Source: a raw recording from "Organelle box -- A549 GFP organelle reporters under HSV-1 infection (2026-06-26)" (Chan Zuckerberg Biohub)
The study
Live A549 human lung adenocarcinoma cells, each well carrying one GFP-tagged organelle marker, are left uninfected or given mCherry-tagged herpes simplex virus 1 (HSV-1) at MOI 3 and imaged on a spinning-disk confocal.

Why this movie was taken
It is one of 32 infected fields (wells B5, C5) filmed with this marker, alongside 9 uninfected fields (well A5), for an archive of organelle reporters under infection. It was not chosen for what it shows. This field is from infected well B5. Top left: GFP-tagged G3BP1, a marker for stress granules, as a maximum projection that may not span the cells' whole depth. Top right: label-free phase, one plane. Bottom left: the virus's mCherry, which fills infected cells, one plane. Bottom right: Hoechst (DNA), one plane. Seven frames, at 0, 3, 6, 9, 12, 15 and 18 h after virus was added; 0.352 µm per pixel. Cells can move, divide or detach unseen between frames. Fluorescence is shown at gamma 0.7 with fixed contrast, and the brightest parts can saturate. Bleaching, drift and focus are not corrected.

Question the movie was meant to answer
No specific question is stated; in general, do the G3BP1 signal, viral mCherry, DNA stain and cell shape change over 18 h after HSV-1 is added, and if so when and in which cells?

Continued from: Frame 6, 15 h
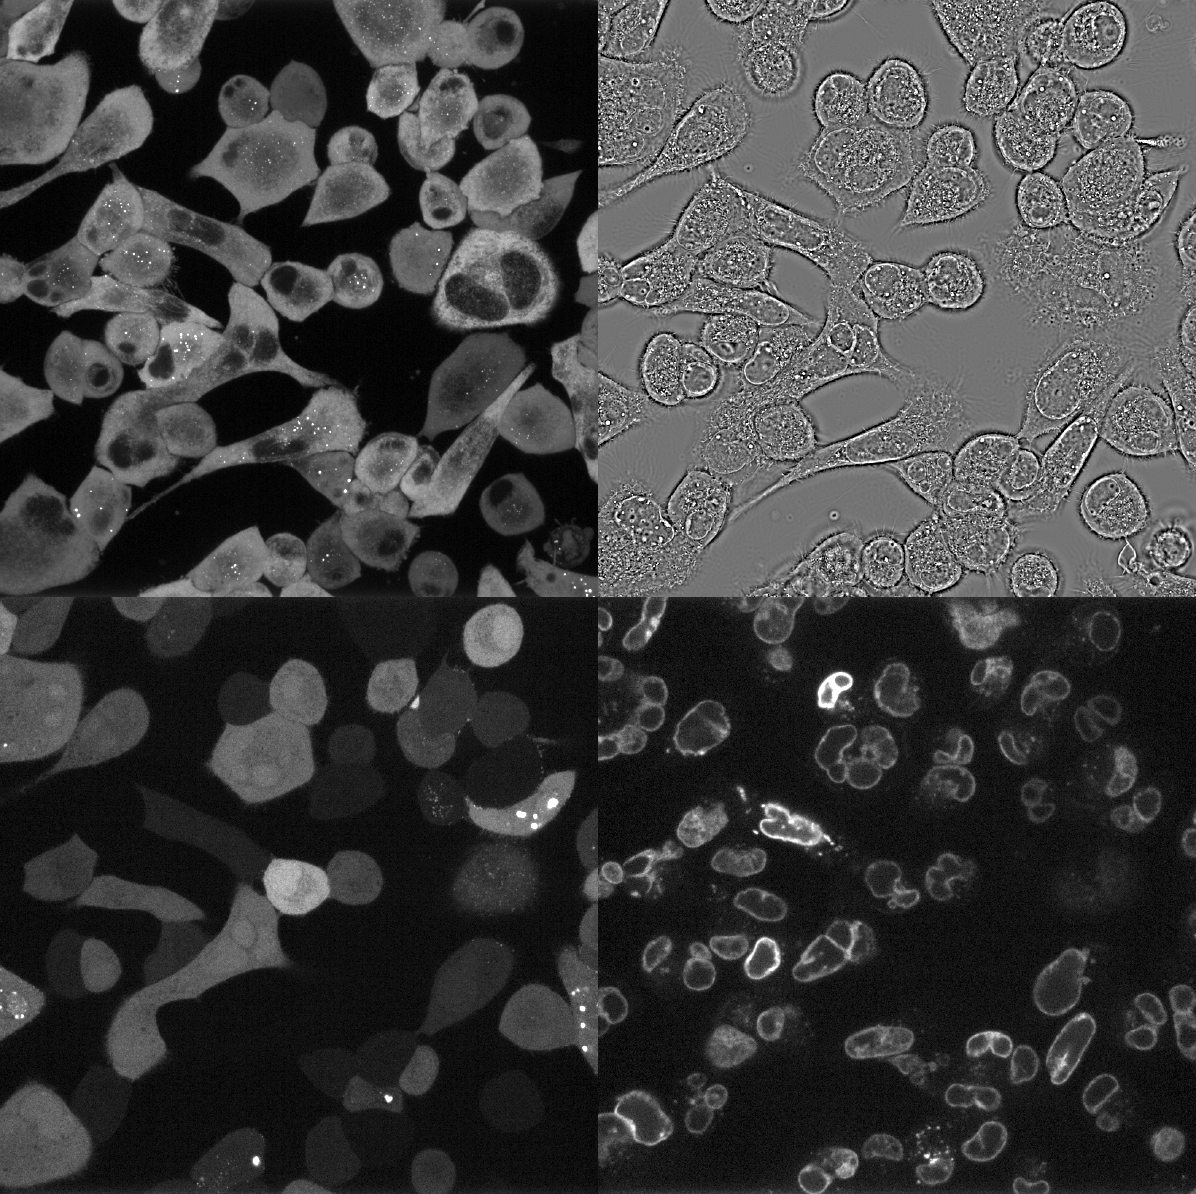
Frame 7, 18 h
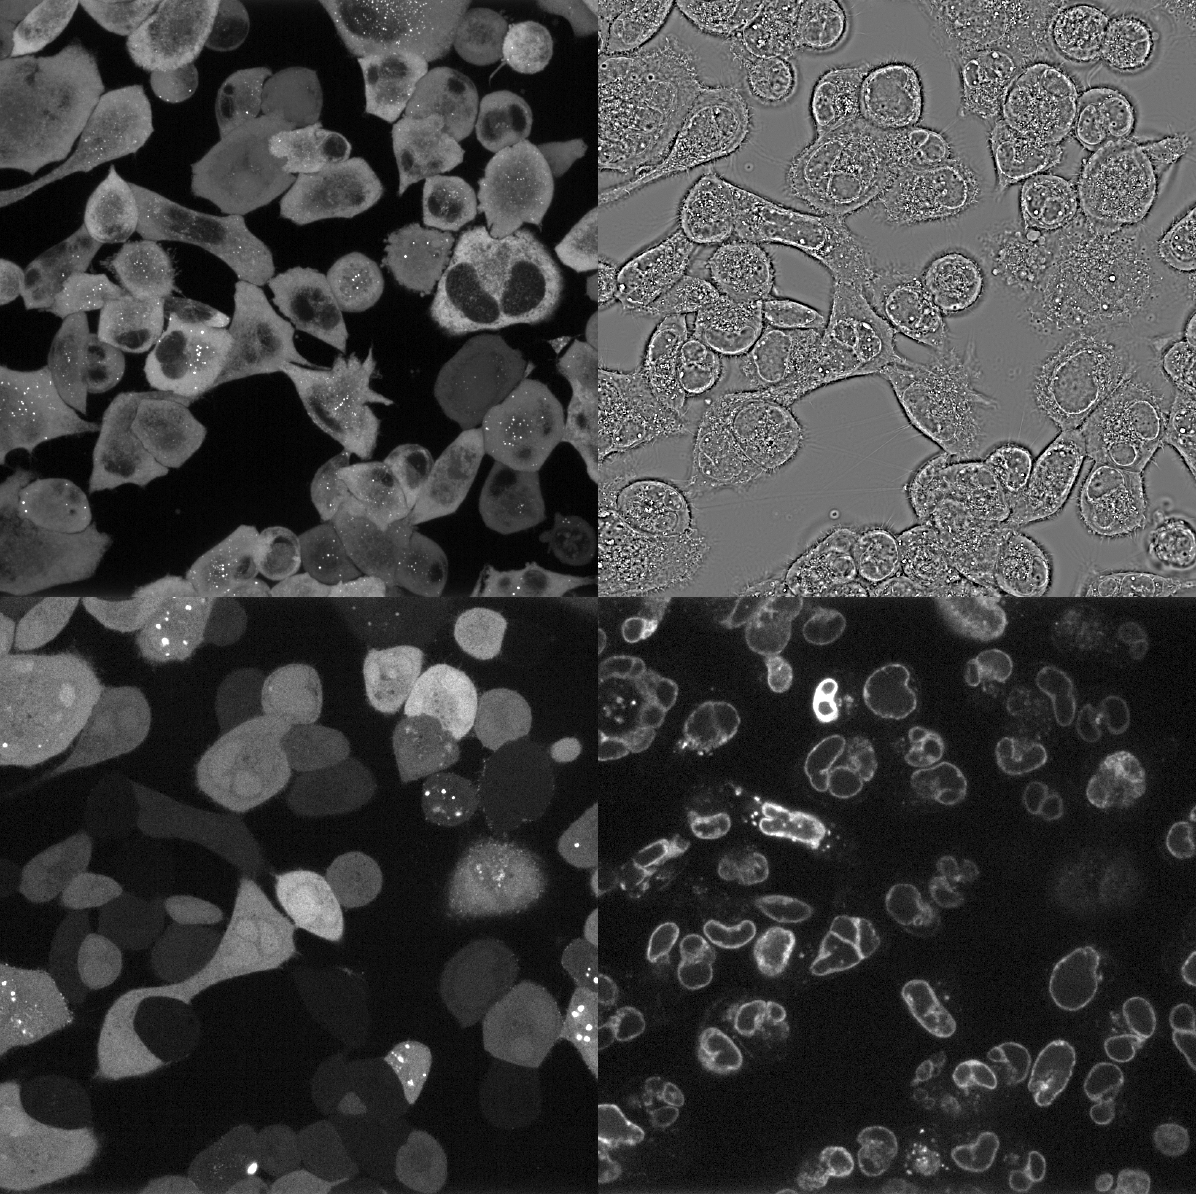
Viral expression is still rising, but the sheet has not collapsed: the attached cells cover about as much substrate as at 12 h, and infection has still not settled on one G3BP1 state. Many mCherry-positive cells are brighter, and strong expressers mostly keep G3BP1 dispersed. Their G3BP1 is also fading: the large spread expresser that was smooth at 9 h is now visibly dimmer, and the cytoplasmic signal across the field is about 40% below 0 h, more than in uninfected fields. Viral shutoff of host protein synthesis could explain this, though the movie does not report synthesis.

Yet the moderately positive rounded cell near the field edge, which had only a few faint puncta at 15 h, now carries many, while its mCherry changes little. The cell beside the multinucleate one also stays punctate. Condensates can therefore form after viral expression begins, so one-way suppression does not hold in every cell. The long, nearly mCherry-negative cell has withdrawn its tail but keeps puncta, while the brightest rounded expresser of 15 h has elongated. A very bright, smooth cell now sits where the brightest 12 h expresser vanished, so that disappearance cannot be counted as a death.

mCherry now forms bright spots in more cells, including between the nuclei of the large binucleate cell, whose G3BP1 stays smooth. These are therefore probably not stress granules; lysosomal mCherry or engulfed debris could explain them. Rim-gathered DNA persists, consistent with replication compartments, but shows neither new virus nor its release.

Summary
In these A549 cells GFP-G3BP1 reports translation stress: it is dispersed when mRNA is being translated and condenses when stress or RNA decay takes hold. HSV-1 can trigger both and can also block them. At 0–3 h G3BP1 was mostly diffuse and mCherry undetectable, though cells had begun retracting by 3 h. By 6 h the sheet had opened and many cells carried puncta, mostly before detectable mCherry, and Hoechst had already drawn to the nuclear rim in the first mCherry cells, probably around viral replication compartments. By 9 h the few clear expressers kept G3BP1 smooth, and rim-gathered DNA reached about a third of nuclei. From 12 to 18 h mCherry spread to most cells. One apparent cell lost its puncta as mCherry rose, whereas others kept or gained them while expressing it. G3BP1 itself dimmed, rim-gathered DNA became widespread, some rounded cells spread again, and most cells stayed attached.

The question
Largely answered for when, less for why. All four readouts change. Rounding is visible by 3 h; covered area falls from about 88% at 3 h to 60% by 12 h, then holds. Sharp G3BP1 puncta more than double from 3 to 6 h, peak at 9 h, halve by 12 h and persist in some cells to 18 h; cytoplasmic G3BP1 signal falls about 40%. Clear mCherry begins in one cell at 6 h, reaches about eight by 9 h, about half the nuclei by 12 h and four-fifths or more by 15–18 h. DNA rearranges from 6 h in the first expressers and from 9 h widely, including in cells with little mCherry. Strong expressers mostly have smooth G3BP1, but positive punctate cells from 12 h rule out a strict rule. Three uninfected fields showed no mCherry, no hollowed nuclei, no puncta outbreak and a smaller G3BP1 decline (about 15–20%); their cells spread and entered mitosis instead. Three further infected fields, two of them from another well, also retracted and rearranged their DNA, with fewer puncta. Infection is therefore the likely cause, but the control cells began sparser, in a different well. Three-hour gaps also make some cell identities uncertain.

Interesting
1. Puncta increase late in a moderately mCherry-positive cell between 15 and 18 h, and another cell gained them between 9 and 12 h after mCherry was already present. Viral control of RNA stress may be incomplete or may fail in some cells. I am confident of the puncta, not of their cause. Frequent imaging with PKR or RNase L knockouts, plus eIF2α-phosphorylation and poly(A) RNA staining, could separate stress granules from RNase L bodies.

2. Cells retract before most express detectable mCherry, and some later spread again. Uninfected fields did not retract, so early viral signalling is likelier than handling, but the inoculum itself could contribute. The reversal is fairly secure. UV-inactivated virus and mock-treated wells at matched density would test it.

3. The long punctate cell has cleared central DNA with almost no mCherry at 18 h. It is probably infected, so reporter brightness may poorly indicate infection stage, perhaps because stress limits mCherry translation. Confidence is moderate; staining ICP8 and measuring mCherry mRNA in the same cells would test this.

